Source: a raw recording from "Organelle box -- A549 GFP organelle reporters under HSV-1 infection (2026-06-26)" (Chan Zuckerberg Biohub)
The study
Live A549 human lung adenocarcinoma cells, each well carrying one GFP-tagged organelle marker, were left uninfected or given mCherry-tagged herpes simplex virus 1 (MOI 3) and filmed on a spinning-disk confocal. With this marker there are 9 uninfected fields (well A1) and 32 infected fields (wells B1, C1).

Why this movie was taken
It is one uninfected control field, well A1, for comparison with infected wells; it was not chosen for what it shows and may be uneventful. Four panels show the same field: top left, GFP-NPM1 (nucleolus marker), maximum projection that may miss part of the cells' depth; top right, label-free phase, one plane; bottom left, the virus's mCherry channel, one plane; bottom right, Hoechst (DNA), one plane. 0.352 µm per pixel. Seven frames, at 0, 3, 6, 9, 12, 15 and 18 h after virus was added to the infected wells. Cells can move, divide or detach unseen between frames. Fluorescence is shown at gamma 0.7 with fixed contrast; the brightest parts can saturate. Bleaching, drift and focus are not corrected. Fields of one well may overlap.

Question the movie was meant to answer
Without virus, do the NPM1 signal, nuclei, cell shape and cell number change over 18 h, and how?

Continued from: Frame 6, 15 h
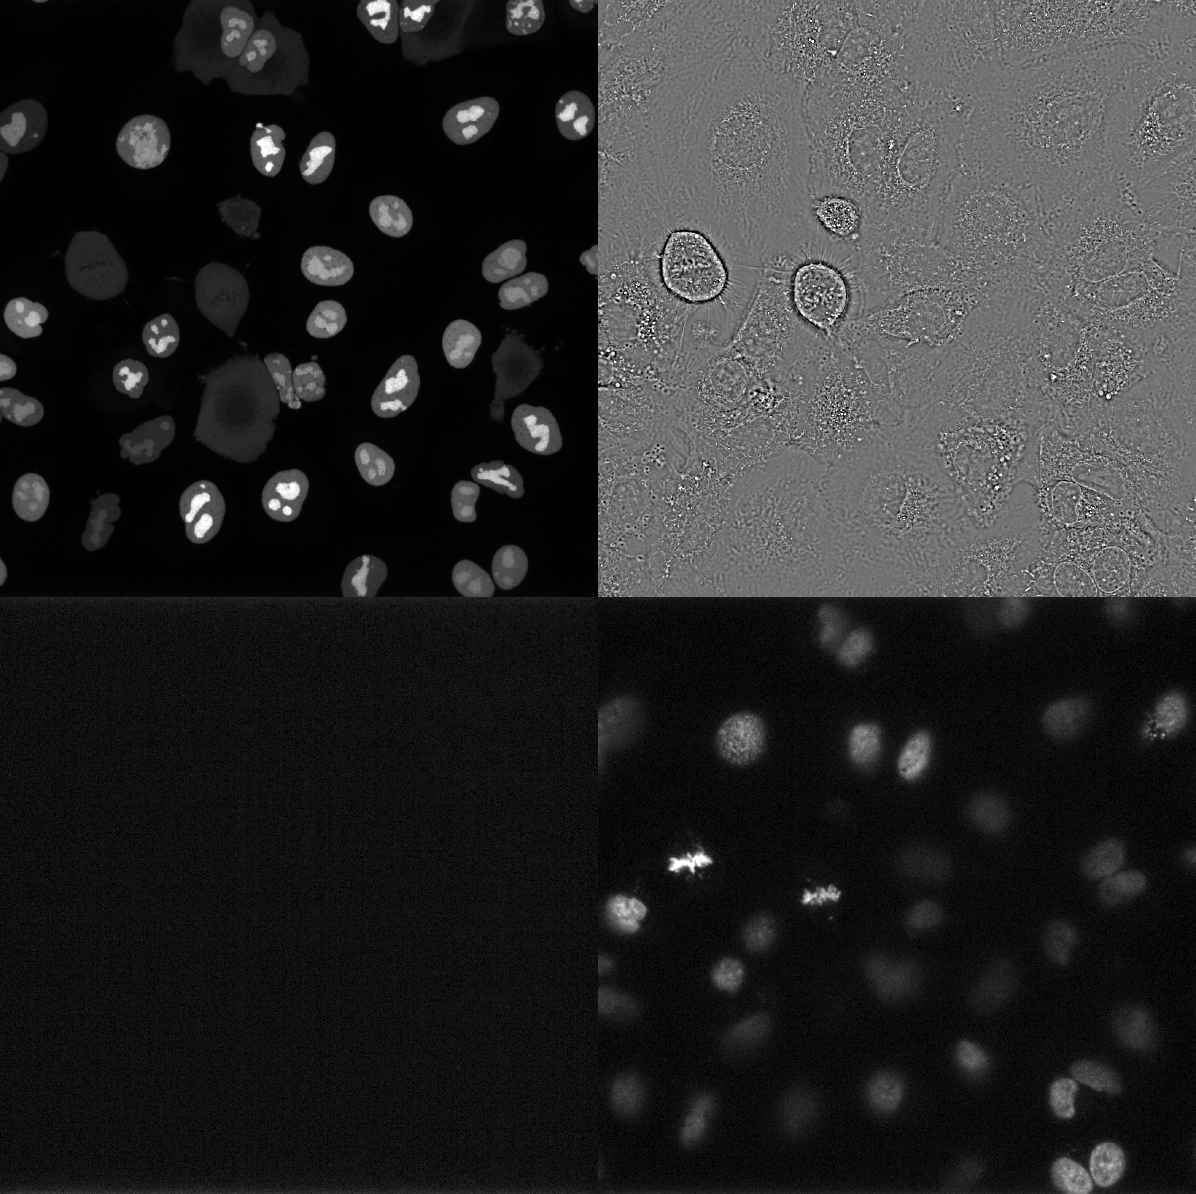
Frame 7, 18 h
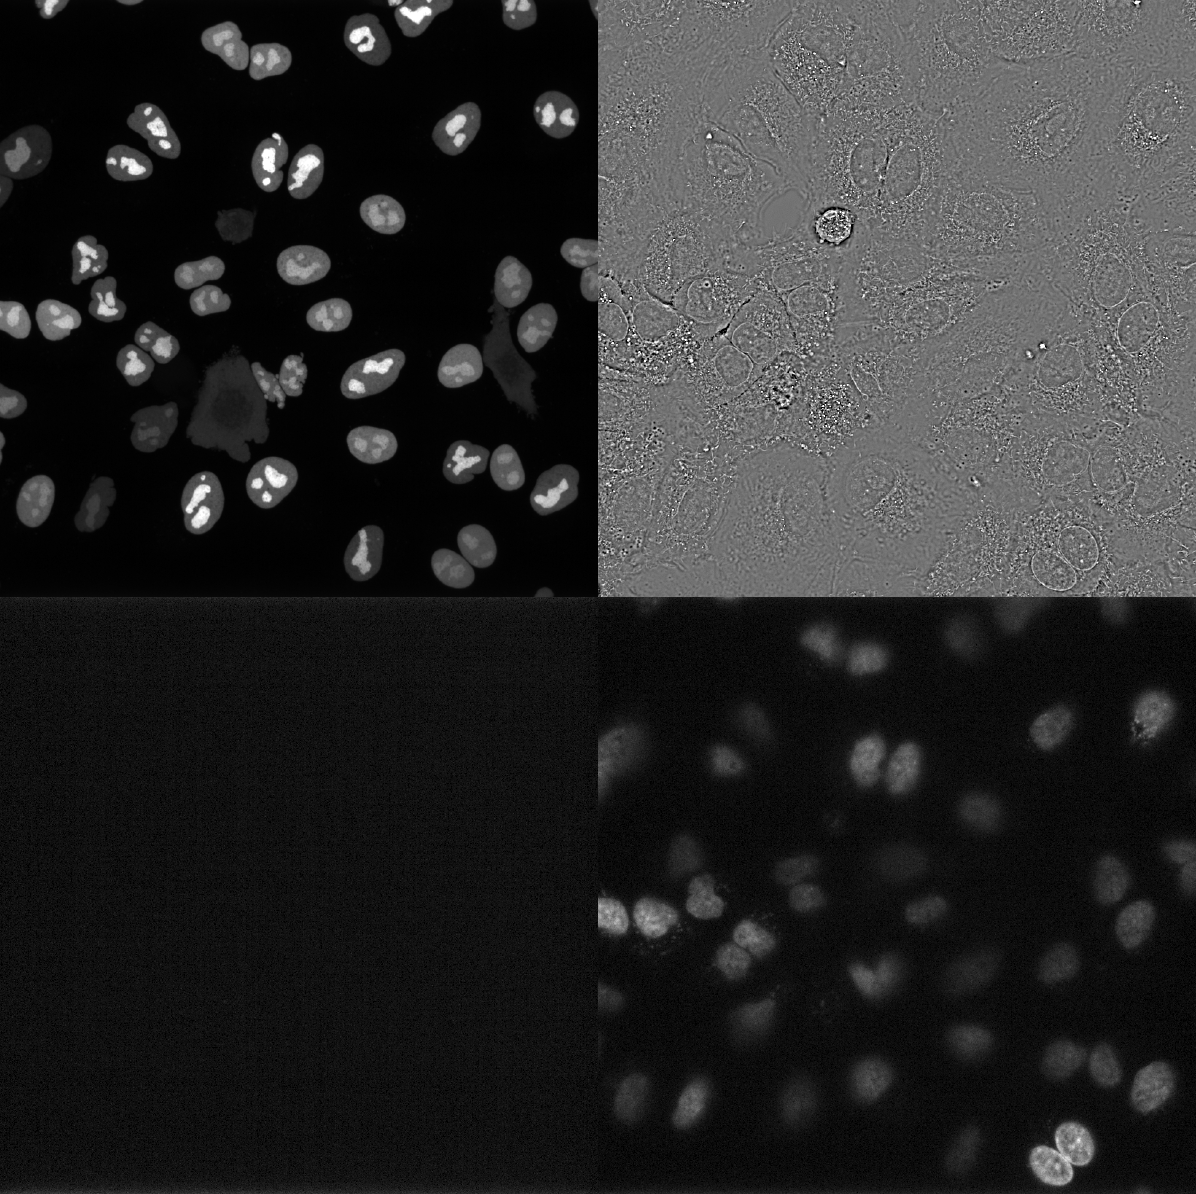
The mitoses open at 15 h have finished, and NPM1 is back in nucleoli. Each metaphase cell at the left has been replaced by two close nuclei with distinct nucleoli, and the grainy nucleus above them by another pair, supporting prophase. Thus a cell can go from prophase to daughters with re-formed nucleoli and little cytoplasmic NPM1 within three hours. The stray chromosomes did not stop division, but the left cell's daughters are strongly lobed, which fits young G1 nuclei or missegregation.

The top pair has cleared its cytoplasmic NPM1, as expected once import is complete. The two presumed anucleate cells still hold theirs: the right one has elongated, suggesting it remains alive, while the large one has a ragged edge and covers about a quarter less area than at 12 h, so it is probably retracting. The small spiky cell has rounded up but has kept nearly its 0 h level of NPM1, so its membrane is probably intact; it may be an anucleate cell rather than a lysed remnant. The DNA-poor cell at the left, by contrast, has lost almost all its NPM1, as expected if it died.

No mitotic figure remains in view. Over 18 h, this uninfected field became more crowded through repeated divisions, while interphase cells kept nucleolar NPM1. Transient dispersal accompanied mitosis, and dispersal without recovery marked DNA-poor cells. Viral mCherry stayed undetectable.

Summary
GFP-NPM1 concentrates in nucleoli through interactions with RNA and protein, above a nucleoplasmic pool. In these uninfected A549 cells its location mainly followed the cell cycle. At 0 h most cells had distinct nucleoli, while one mitotic cell had condensed chromosomes and NPM1 spread throughout. Inferred divisions recurred: new nuclear pairs appeared at 3 and 6 h, then a cluster at 9 h included early G1 pairs with nucleoli already re-formed but NPM1 still cytoplasmic. Telophase-like cells at 9 and 12 h had NPM1 nearly twice as strong over the compact DNA as around it, whereas two metaphase-like plates at 15 h had slightly less NPM1 than their cytoplasm. By 18 h nucleolated pairs had replaced those mitoses, and cytoplasmic NPM1 had cleared from the top pair, probably by nuclear import. In one inferred daughter, nucleoli merged stepwise between 6 and 12 h, and the merged areas roughly matched the sum of the parts. Migration, spreading and division filled the open spaces. Some divisions were probably abnormal, leaving lobed or fragmented nuclei and DNA-poor cells with diffuse NPM1. Three-hour sampling means most mother–daughter links are inferred.

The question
Partly answered. Without virus, interphase NPM1 stayed nucleolar (0 versus 18 h), and neither mean nuclear NPM1 nor median nuclear area (about 175 µm²) showed a lasting trend. Dispersal accompanied mitosis and early G1 (0, 9, 12, 15 h) and reversed by 18 h in the cells seen at metaphase. It did not reverse in DNA-poor cells: a small spiky one kept diffuse NPM1 for all 18 h, a large one from 9 h and another from 15 h, while one at the left lost nearly all its NPM1 over the movie and probably died. Nuclei moved and changed outline, and some became lobed. Cells rounded to divide and otherwise spread, so open surface fell from about 14% to under 1%. Visible nuclei rose from roughly 27, plus one mitotic cell, to about 47–51, depending on how edge slivers are counted; migration contributes, so this is not a division rate. Hoechst intensity comparisons are unreliable because focus varies, and a maximum projection does not give total NPM1 in rounded cells. Viral mCherry was undetectable in every frame. One field cannot show how typical this is.

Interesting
1. A large cell beside fragmented nuclei kept diffuse NPM1 without detectable DNA from 9 to 18 h, at first holding about as much NPM1 signal as those nuclei together. It may be an anucleate daughter of a division that sent all chromosomes to its sister. Confidence is moderate, because Hoechst covers one plane. Hoechst z-stacks, a nuclear-envelope marker and frames every few minutes would test it.

2. Lobed daughters and stray chromosomes recurred. They could reflect A549 chromosomal instability or damage from Hoechst plus illumination; in another human cell line, strong light delays chromosome alignment [PMC10620154]. Some nuclei were already lobed at 0 h, so imaging cannot explain all of it. The abnormal shapes are clear; the cause is unknown. Comparing missegregation with and without Hoechst, at several light doses, using tagged histone, would separate these.

3. Nucleolar contrast may ease before division, but it is not a simple G2 sign. The pale-banded nucleus fell from about 2.4 to 1.9 times its nucleoplasm over 0–9 h, and the later prophase nucleus from about 5 to 4 over 12 h, then to 2.4 at 15 h. The top nucleus, however, sat at about 1.5–1.7 throughout the 12 h before it divided, and one bright nucleus was still near 4.5 at its last view before division. Two nuclei tracked for 18 h without dividing changed little. Confidence is low, partly because the brightest nucleoli saturate. Tracking NPM1 contrast with a FUCCI or PCNA reporter would test it.

